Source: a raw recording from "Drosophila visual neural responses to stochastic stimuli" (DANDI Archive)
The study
The authors alter ion channel expression in single cell types of the fly motion-detection circuit, and ask how the timing of excitatory and inhibitory inputs relates to the speed tuning of the direction-selective T4 (light-edge) and T5 (dark-edge) neurons.

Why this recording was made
It is one of many from control and manipulated flies. By its label (T4T5_GC6f_Mi1) this female is a genetic control with the Mi1 driver and no channel manipulation. The optic lobe of the living fly is imaged by two-photon microscopy (930 nm); T4 and T5 express GCaMP6f, brighter as calcium rises. Left: fluorescence, fixed contrast. Right: dF/F against each pixel's 25th percentile in the clip (-100% black to +4019% white). Visual stimuli were used in the session, but what was shown during this clip is not stored. The clip covers 0 to 59.69 s, 195 frames about 0.31 s apart, each averaging 4 raw frames (raw 1-780 of 11199), with 1 px smoothing; times assume 13 Hz (the series header says 3 Hz). Scale not recorded. Frames appear already motion-corrected; 427 raw frames shifted by over 8 px were moved back, leaving black margins and possible jumps, and pixels black for part of the clip can have an unreliable dF/F baseline. Horizontal stripes or uniform flicker are probably stray stimulus light.

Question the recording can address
Does T4/T5 fluorescence change during this minute in a control fly, and if so where and when, as distinct from image shifts or stray light?

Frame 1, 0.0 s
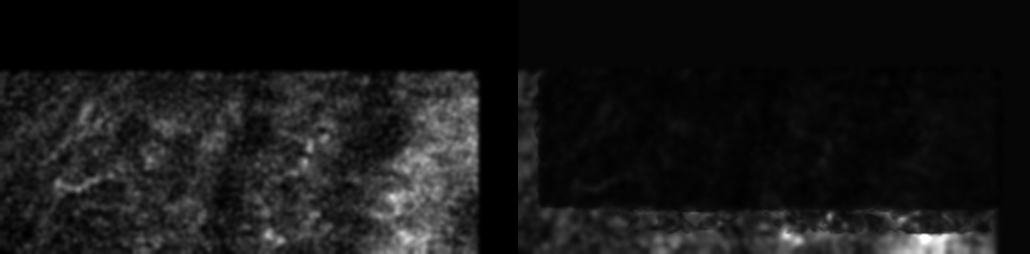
T4 and T5 neurons report motion in the fly's visual system: T4 dendrites in the medulla read moving light edges, T5 dendrites in the lobula read moving dark edges, and both send axons into four lobula plate layers, each tuned to one direction. From other work, Mi1 is a fast excitatory, ON-pathway input to T4. A T4 cell responds to its preferred direction when excitation and inhibition from neighbouring points in visual space arrive with the right relative delays, so altering the conductances of an input cell could shift speed tuning. This control carries the Mi1 driver but no channel manipulation, so its inputs should keep near-normal timing.

GCaMP6f here reports calcium in T4 and T5 together. The indicator fills a dense, mottled neuropil, brightest in one broad band, probably packed terminals or dendrites; a thin, bright process is probably a neurite, and darker gaps may be tracts or unlabelled tissue. The plane does not let me assign layers or separate T4 from T5.

Most of the tissue sits at low, uneven baseline fluorescence, with little dF/F and no clear activated column. The high dF/F along the border belongs to pixels with unreliable baselines, so it is not evidence of calcium entry.

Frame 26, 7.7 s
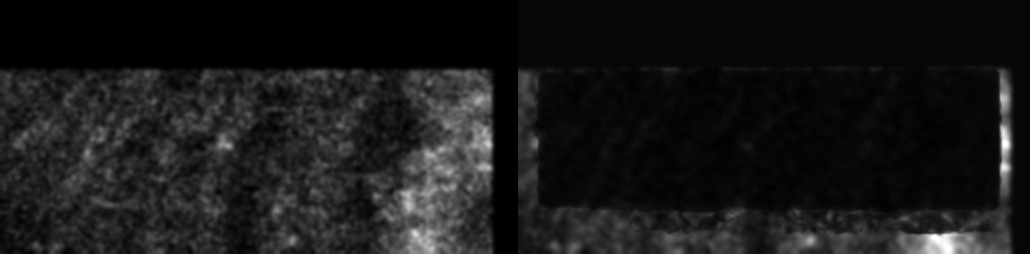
T4 and T5 show no clear calcium response over these eight seconds. The densely labelled band keeps its baseline brightness and its boundary with the darker gap, and no column or layer brightens and then decays. A transient of ordinary size could still be hidden, since the dF/F scale runs to about 4000%.

The thin neurite and neighbouring puncta present at the start are lost by 1.2 s and do not clearly return. GCaMP6f can dim that fast, so falling calcium is possible. However, the tissue also shifted within the field and its fine texture changed, so the brain probably moved and carried the neurite out of the focal plane. In living flies, muscle contractions commonly cause such movement.

A brief loss of signal along one edge near 6.5 s reflects frame realignment rather than synchronous silencing. One small spot beside the central gap stands out at 7.7 s, possibly a varicosity, but a single sample cannot establish activity.

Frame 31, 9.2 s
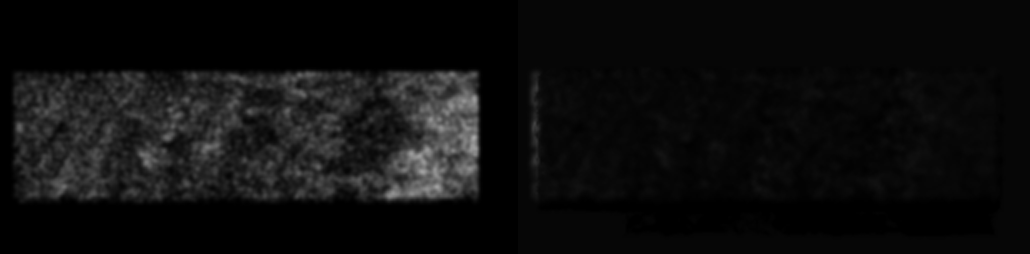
T4 and T5 still show no localized calcium response; the change here is best explained by the brain moving. A thin neurite and a bright punctum, probably a varicosity, come into view at 8.3 s, are sharper at 8.6 s and are lost by 8.9 s. The tissue texture changes with them: the spot beside the central gap fades by 8.3 s, while another cluster becomes visible farther from the densely labelled band at 8.6 s and persists to 9.2 s. Different structures swapping in and out within a few tenths of a second suggest that the focal plane is crossing different arbors, although calcium rising in the cluster cannot be excluded.

If this is the neurite seen at the start, its reappearance favours movement over loss of calcium. The isolated spot at 7.7 s gains no support as a lasting response.

The largest displacement follows at 8.9–9.2 s, when realignment crops the tissue. The dense band keeps similar brightness where it remains visible, so the dark margins do not mean the neurons fell silent.

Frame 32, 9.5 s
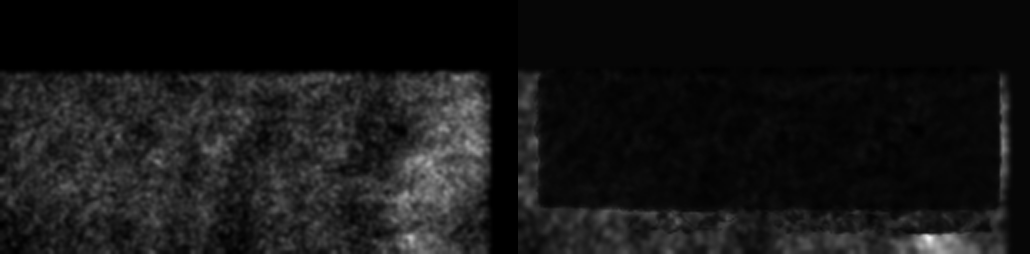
T4 and T5 again show no calcium response that can be separated from movement. The densely labelled band keeps roughly the same brightness and its boundary with the darker gap, yet its fine texture is replaced: the small rings with dark centres at 9.2 s, perhaps labelled processes around unlabelled profiles, have no clear counterparts at 9.5 s. Calcium entry would brighten existing arbors, not rearrange them within 0.3 s, so the brain probably moved and the plane now cuts other parts of the neuropil, although noise and blending of displaced raw frames could add to the change.

Realignment has also brought a strip of tissue into view beyond the band, including a bright patch that may be more dense T4/T5 arbor. Its very high dF/F reflects pixels that are black for much of the clip, not synchronous firing. Within the reliably sampled neuropil, dF/F stays low, with no column or layer standing out, but small responses could still be hidden.

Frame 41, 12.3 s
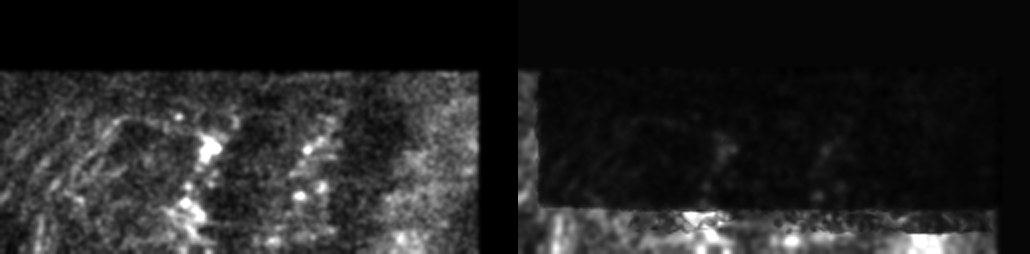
The first strong rise of the clip begins in the T4/T5 arbors at 12.3 s, and calcium entry is now its most likely cause. Clumps and beads, probably varicosities, shine in two strips on either side of a dark gap, along with a thin looping neurite and fine parallel processes farther from the densely labelled band. Mean signal in each strip rises by 70–80% within 0.3 s while the band gains only about 6%, so uniform stray light cannot explain it.

The brightest clump lies near a faint strand visible at 11.4–11.7 s, so some of these arbors were already in or near the plane. The band's edge and the dark gap hold their places through the jump, so the tissue did not slide sideways, although a small change of depth would not show in that way. The thin neurites brighten at the same moment; this could be sharper focus, but calcium entering labelled axons would brighten them too. In two other control flies recorded in the same way, local arbors also brighten at about this time in the clip. That favours calcium driven by a shared visual stimulus over chance movement, though the stimulus itself is not stored.

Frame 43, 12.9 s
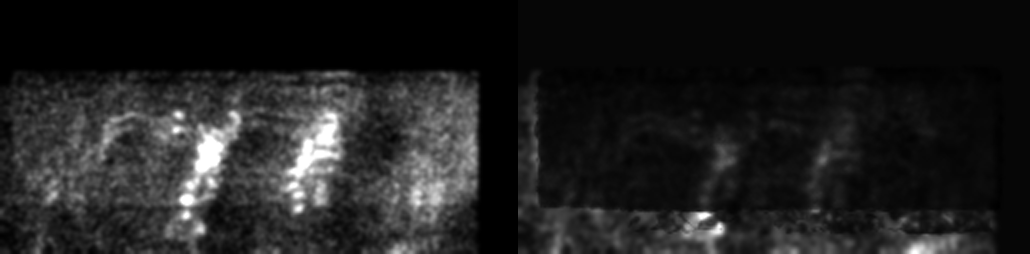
Both strips of T4/T5 arbor keep gaining signal and reach their peak at 12.9 s, more than three times their level just before the rise. From 12.3 to 12.6 s several beads brighten in place and the looping neurite keeps its course, as calcium entering varicosities through voltage-gated channels would produce. The tissue does not slide at this step and the bead pattern is well preserved, so refocusing alone is a weaker explanation.

The response also advances along the strips. Beads at one end are bright first, and by 12.9 s signal is growing toward the opposite end, especially in the strip nearer the band. Neighbouring columns of the lobula plate serve neighbouring points in visual space, so an edge crossing the fly's view could recruit terminals in this order.

Some movement contributes at 12.9 s, when fine texture changes and displaced frames are averaged; the dimmer tissue beyond the seam reflects this averaging, not falling calcium. The band is no longer flat: it is about 20% brighter than at 12.0 s, and the dark gaps brighten too. A diffuse component, from stray stimulus light or light scattered from the bright strips, is therefore added to the local response, but it is far too small to explain it.

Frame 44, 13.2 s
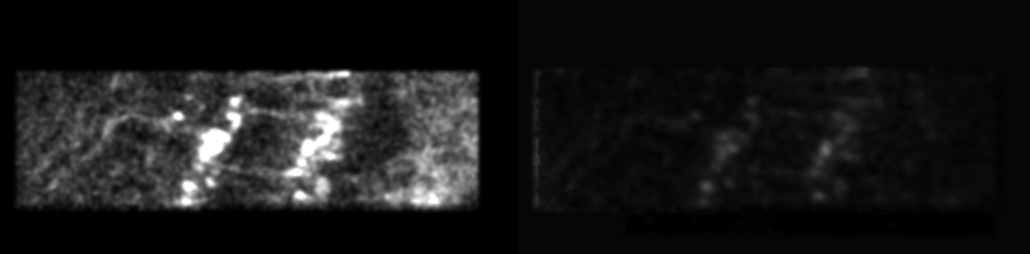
Signal stays high in both strips of T4/T5 arbor at 13.2 s, within a few percent of its peak, about 0.9 s after it first appeared. The largest clump in the strip farther from the densely labelled band keeps its place, as sustained calcium in a group of varicosities would. Its fluorescence is clipped, which could hide a modest fall.

The balance along the strips is still changing: beads at the end that lit first are dimming while those at the opposite end brighten, in both strips. A simple loss or gain of focus would not readily produce this ordered exchange, whereas terminals in successive columns following a moving edge would. Thin neurites crossing the gap between the strips, first seen at 12.6 s, now stand out clearly. They may be axons or branches joining arbors on either side, which would fit terminals in two lobula plate layers, though this plane cannot confirm it.

The band has also brightened, to about a third above its level at 12.0 s. It gains more than the dark gaps do, so stray light that lifts the whole field equally does not account for all of it; a weaker calcium signal in the band or scattered light are possible. The tissue lost at the edge was cropped by realignment and did not fall silent.

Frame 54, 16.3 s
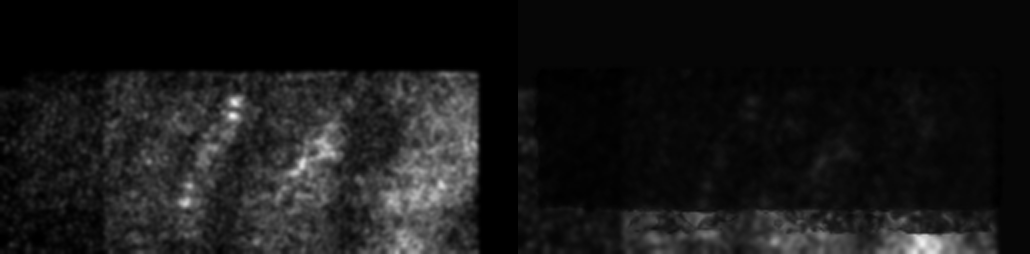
Fluorescence in both strips of T4/T5 arbor declines over about 2.5 s, which is strong support for a calcium transient. It falls steeply from 13.5 to 14.2 s and then more slowly. By 15.7 s the strip farther from the densely labelled band has lost about 80% of its rise and the nearer strip about three quarters, so a clear residue remains. The beads dim in place: from 13.5 to 16.3 s the tissue holds still and the bead pattern is largely preserved from frame to frame. Calcium clearance from varicosities would produce this, with continuing input perhaps prolonging the tail beyond the decay of GCaMP6f itself.

Beads at the end that lit last are also among the last to dim in the farther strip, as expected if activity travelled along it. The looping neurite fades by about 14 s, the parallel processes sharpen briefly and then fade too; small depth changes may contribute, but the strips do not vanish with them.

The band follows a different course. It is brightest at 13.8 s, about a second after the strips, roughly a third above its level at 12.0 s, and is still nearly a fifth above it at 15.7 s. Bleaching or lost illumination cannot explain such a rise and fall. At 16.3 s realignment uncovers more tissue, whose high dF/F reflects an unreliable baseline rather than new activity.

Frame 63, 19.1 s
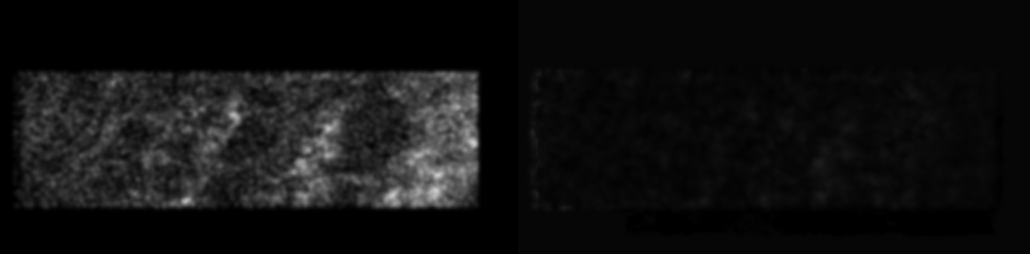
T4 and T5 settle further toward rest, but unevenly. The strip nearer the densely labelled band first strengthens again, from its low at 15.7 s to about 20% brighter at 17.2–17.5 s, then both strips fall by 18.2 s. A brief second calcium rise is possible. However, the tissue shifts and its texture is replaced at 16.9 s, in the middle of this change, so a new plane through the same arbors explains it as well.

Beads in both strips, probably varicosities, sharpen at 16.6–17.2 s, blur by 17.8 s and are fainter and rearranged by 18.2 s, again in step with movement. The unlabelled gap beside the band also looks rounder from 18.2 s, as expected if the plane has shifted slightly.

Both strips stay visible in about the same places to 19.1 s without shining as they did at 12–14 s. That supports calcium as the main source of the bright episode, since the labelled arbors are still near the plane. The band continues its slow fall toward its level before the episode. The high-dF/F tissue lost at 19.1 s was cropped by realignment, so its loss says nothing about silencing.

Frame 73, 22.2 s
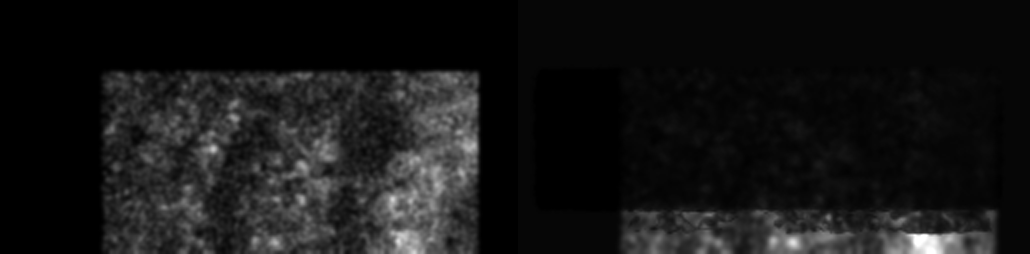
T4 and T5 hold a low, nearly steady signal for another three seconds, with no localized calcium transient. Both strips nevertheless remain brighter than before 12 s, by about 20% in the strip farther from the densely labelled band and 40% in the nearer one. Part of this is diffuse, because the dark gaps have risen too; the remainder in the nearer strip could be residual calcium or a slightly different plane. In two other control flies the darkest tissue also stays brighter through this part of the clip, so some of the diffuse signal is probably light from the stimulus display.

Beads in the farther strip, probably varicosities, stay in a short oblique row from about 19.7 to 21.2 s. One stands out at 20.6 s and then fades back into the row, a change no larger than the flicker caused by noise and small focus shifts.

At 22.2 s a large displacement of the field crops tissue far from the band and uncovers neuropil along another edge. The band and its neighbouring dark gap continue into this tissue, suggesting extended anatomical zones. Its very high dF/F comes from an unreliable baseline, so it does not show that these neurons have become active.

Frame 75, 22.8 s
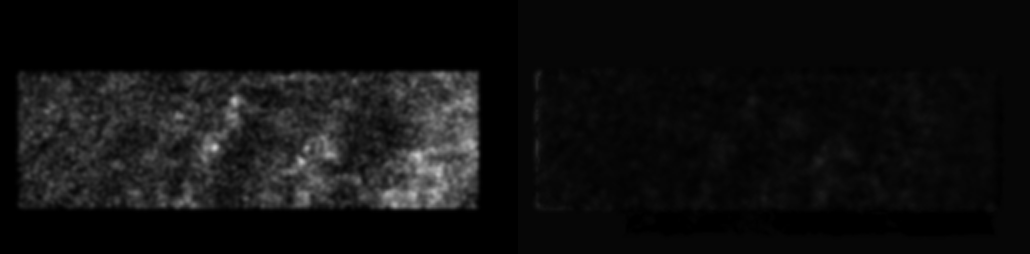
T4 and T5 stay near resting calcium through this brief interval. In the strip of arbor farther from the densely labelled band, two small clusters of beads, probably varicosities, hold their places from 22.2 to 22.8 s and stand out slightly more by the end, and a compact cluster remains in the nearer strip. Their dF/F rises barely above the background, so slight refocusing or noise explains this as well as a small calcium fluctuation would. The persistence of these landmarks across the large displacement suggests that realignment recovered much the same arbors, even though the fine texture around them, including that within the band, still changes.

At 22.8 s the neuropil uncovered earlier is cropped again, so the loss of its very high dF/F does not mean that those neurons fell silent. Tissue far from the band returns at low, mottled fluorescence with no distinct active arbor; it is probably sparsely labelled or at rest.

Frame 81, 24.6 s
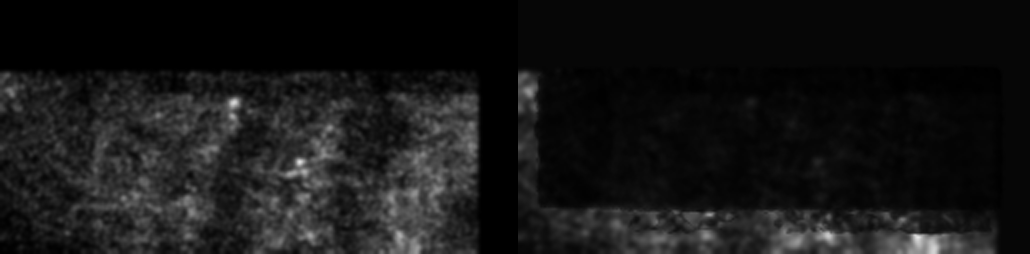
A brief signal rise in the T4/T5 strip nearer the densely labelled band is probably a weak calcium transient. Its clustered beads, probably varicosities, brighten from 22.8 to 23.7 s, when the strip's mean is about a third higher, then fade to one bead and a short process by 24.6 s. The outermost beads of the farther strip brighten too, peaking slightly earlier at 23.4 s, while that strip's other cluster is lost by 24.0 s. The band does not brighten at all, so uniform stray light is unlikely, and the bead pattern is well preserved from frame to frame, so most of the change happens in arbors that stay in view. The rise remains far below that at 12–15 s.

A thin neurite crossing the nearer strip also becomes visible. A small focus shift could reveal it, but so could calcium in the process itself.

The last part of the fade overlaps with displacement from 24.0 s, so its rate is not a clean measure of calcium clearance. By 24.6 s the band is dimmer and its texture blurred, probably through blending of displaced or lost frames. Realignment uncovers more neuropil, where both strips and the band seem to continue; its high dF/F again reflects an unreliable baseline.

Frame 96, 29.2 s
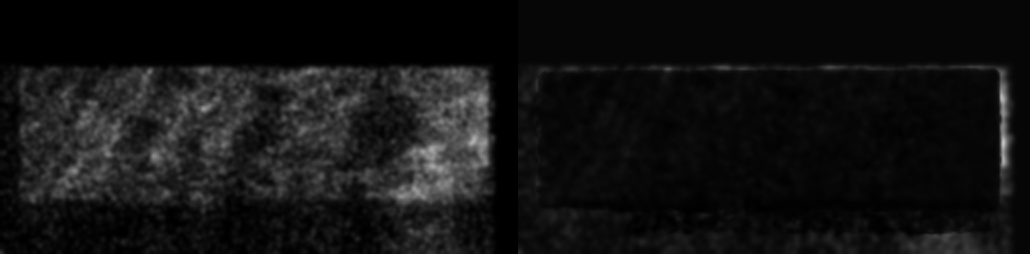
A new set of T4/T5 arbors lights up from 24.9 to 25.8 s, distinct from the strips that shone at 12–15 s. One cluster of varicosities lies beyond the farther strip and another in the dark gap between the strips, each displaced by roughly half the distance between the strips; one end of the nearer strip joins them slightly later. The first two roughly double in signal within about 0.6 s, then fade over about two seconds. Through 25.5 s the dark gap beside the densely labelled band and the band's edge have moved little, so the old strips have not simply slid into new positions.

Two other control flies also brighten locally at about this time, which favours a visual response. In this fly and those, diffuse light in the darkest tissue falls around now. A darkening display that excites T5 would fit, but the stimulus is not stored. Interleaved arbors could be terminals in neighbouring lobula plate layers, which represent opposite directions (PMC7069908), or arbors exposed by a new depth.

Movement adds to the picture: texture changes as the arbors light up, and from 25.8 s the tissue shifts by about a tenth of the strip spacing. Fine parallel neurites, perhaps axons, are distinct from 26.2 to 28.3 s as the varicosities fade. By 29.2 s both strips and neurites are faint, while cropping removes neighbouring tissue, which is not evidence of silencing.

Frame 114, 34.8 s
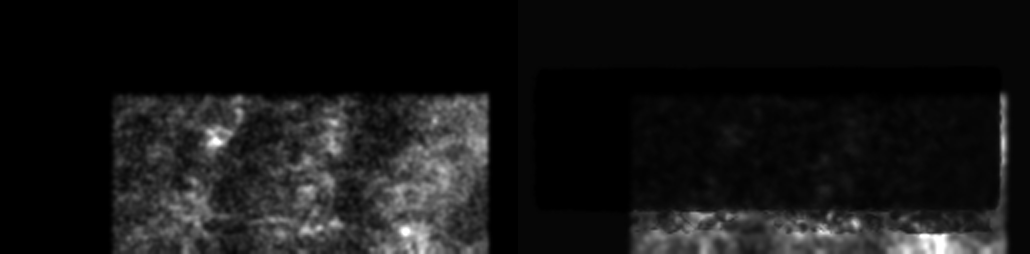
T4/T5 varicosities in both strips brighten again, in a clear calcium transient that appears to travel along the arbors. Signal is low through 32.3 s and the tissue shifts just before 32.6 s, but from then on the landmarks hold still, so the rise is not produced by the strips sliding into view. By 32.9 s clumps shine at one end of both strips. Signal then reaches the middle of the strips at 33.5 s and their opposite end by 33.8–34.2 s, the farther strip peaking slightly before the nearer. By 34.8 s both have lost much of the rise roughly in place, as calcium clearance would produce.

Successive recruitment of neighbouring columns by an edge crossing visual space would give this order. It runs opposite to the progression at 12–14 s. In another control fly, bright arbors also sweep across the tissue over the same two seconds and in reverse of that fly's own earlier sweep. A visual stimulus shared by both flies is therefore the best explanation, though it is not stored.

The densely labelled band brightens by about a fifth, far less than the strips. The parallel neurites beyond the farther strip are visible both before the rise and at 33.8 s, so a similar plane contains dim and then bright varicosities. The whole field darkens at 33.2 s because displaced frames were lost in the average. Tissue newly uncovered at 34.8 s has an unreliable baseline.

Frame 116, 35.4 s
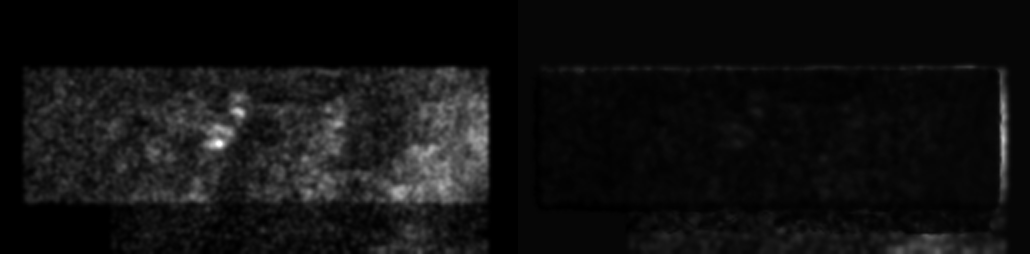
T4/T5 calcium signal is falling to a plateau rather than straight to rest. Between 34.8 and 35.4 s the strip nearer the densely labelled band loses about a further sixth of its signal and the farther strip about a tenth, and both stay above their level before the response. The largest clump in the farther strip keeps its place and resolves into beads by 35.1 s, while another bead becomes distinct where the hooked process ran; both remain at 35.4 s. Continued calcium entry in a few terminals could sustain them while their neighbours clear calcium, although sharper focus would also turn a clump and process into separate beads.

One bead stands out in the nearer strip at 35.1 s and is weaker at 35.4 s. The thin process crossing the gap between the strips also fades by 35.1 s. The tissue itself does not move over these frames and the bead pattern is largely preserved, so falling calcium explains the fading at least as well as a change of plane.

At 35.4 s realignment restores tissue far from the band, dim and without a distinct active arbor. The darker tissue beyond the seam reflects averaging of shifted frames, not silencing.

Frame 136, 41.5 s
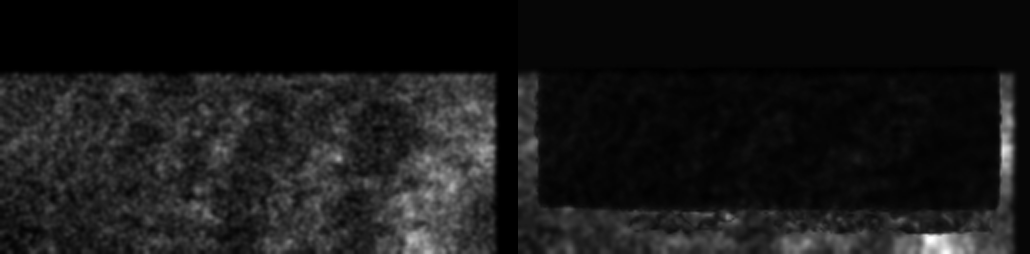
T4 and T5 show a second, smaller calcium rise at 36.6–36.9 s before returning toward rest. The strip nearer the densely labelled band jumps by about 40% within 0.3 s as several beads, probably varicosities, light together; the farther strip gains about 15%, mostly in its largest clump. The tissue shifts by less than a bead's width and the bead pattern persists, while the band barely changes, so neither movement nor uniform stray light readily explains it. Renewed input to the same terminals is more likely. Both strips then dim in place over about a second and are diffuse by 38.5 s.

Before this rise the two strips were out of step: the largest clump of the farther strip stayed bright through 36.3 s while the nearer strip was faint. Terminals in the two strips may therefore clear calcium, or be driven, on different schedules.

The 35.4 and 37.5 s frames are cropped alike, so the clump's dimming is not simply a cropping effect. By 41.5 s both strips are faint traces, still somewhat above their level before the response, and so are the dark gaps, which suggests that part of the remaining signal is diffuse light. Newly uncovered neuropil again has an unreliable baseline, so its high dF/F is not activity.

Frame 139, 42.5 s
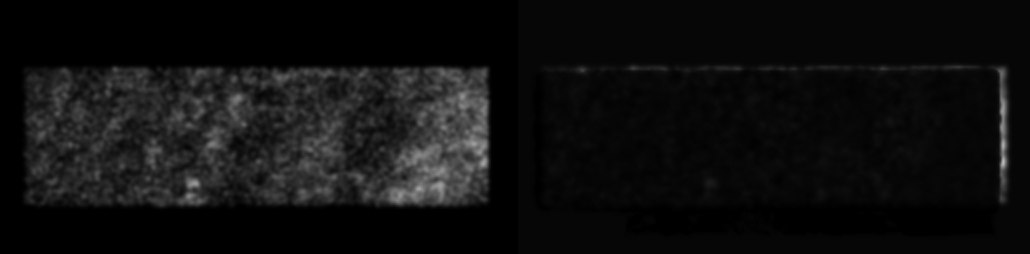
One small group of T4/T5 varicosities in the strip farther from the densely labelled band may take up a little calcium, while the rest of the tissue stays near rest. A faint bead at 41.8 s lies at almost the same place as a brighter, compact cluster at 42.2–42.5 s. dF/F rises slightly there too, just inside the reliably sampled tissue, but far less than at 12–15 s. The nearer strip does not follow: its beads at 41.5–41.8 s blur away, so uniform stray light is unlikely.

Movement remains a strong alternative. The cluster brightens just as a large displacement begins, and the band's texture is rearranged, with arched processes at 42.5 s that have no clear earlier counterpart, while its overall brightness changes little. A new focal depth could therefore reveal these varicosities without calcium entry. The neuropil uncovered earlier is cropped in two steps, so its vanishing high dF/F does not report silencing.

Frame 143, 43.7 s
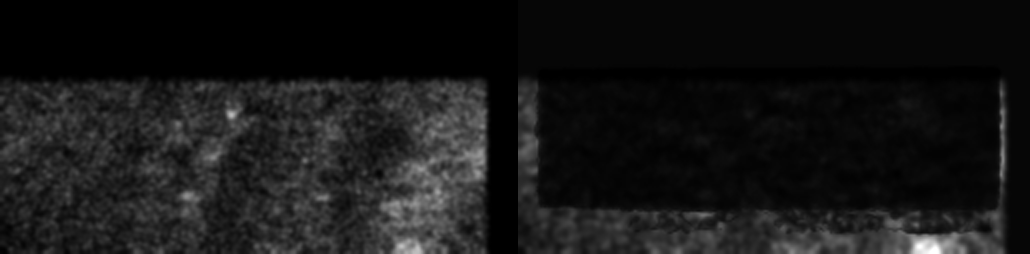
T4 and T5 stay near resting calcium, and the small group of varicosities that brightened at 42.2–42.5 s only flickers. In the strip farther from the densely labelled band, that cluster is lost at 42.8 s although its site is still in view, but a weaker bead is back in almost the same place at 43.1 s and one lies near there again at 43.7 s. Other beads stand out too: one partway along the strip at 42.8–43.1 s, and one near its far end by 43.4–43.7 s. Brief calcium entry into separate terminals could do this, but dF/F barely rises at any of them. Beads that come and go within a frame or two fit noise and a shifting focal plane better, so the case for calcium uptake in that cluster stays weak.

The band supports movement too: small rings with dark centres, perhaps labelled processes around unlabelled profiles, appear at 43.4 s and are rearranged by 43.7 s, while overall brightness holds. Realignment also uncovers a bright patch beyond the band, probably the dense arbor glimpsed at 9.5 s; its high dF/F again reflects an unreliable baseline.

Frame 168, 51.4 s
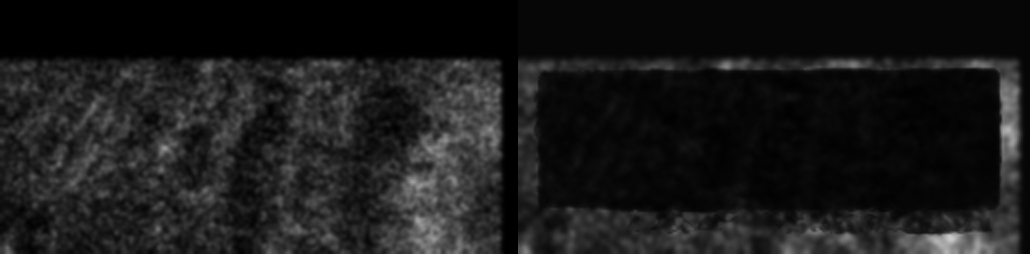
T4 and T5 respond again from 44.9 to 46.5 s, mainly in arbors beside the earlier strips rather than along them. Two bright spots appear beyond one end of the nearer strip at 44.9 s and persist; beads next to them light by 45.2 s, more than doubling the local signal, and others farther along light at 45.8–46.2 s, while the first are fading. This row runs through the edge of the dark gap between the strips. Landmarks move little, so the strips have not slid there. The order suggests successive columns recruited by an edge crossing visual space. Two other control flies brighten locally at 45–46 s, one of them in a similar sweep, so a shared visual stimulus is likely. The signal has largely gone by 47.4 s.

Diffuse light in the dark gaps falls as the event ends, as it also does in those flies. A darkening display exciting T5 would fit, but the stimulus is not stored.

The parallel neurites beyond the farther strip are then sharp at 47.4 s, faint at 48.9 s, sharp again at 50.2 s and fading at 51.4 s, with shifts in the cropped margins, so the brain is probably moving between recurring positions and depths. Both strips stay dim as the neurites return. One compact cluster beyond the farther strip brightens at 50.5–51.1 s; brief calcium entry or a change of plane could explain it.

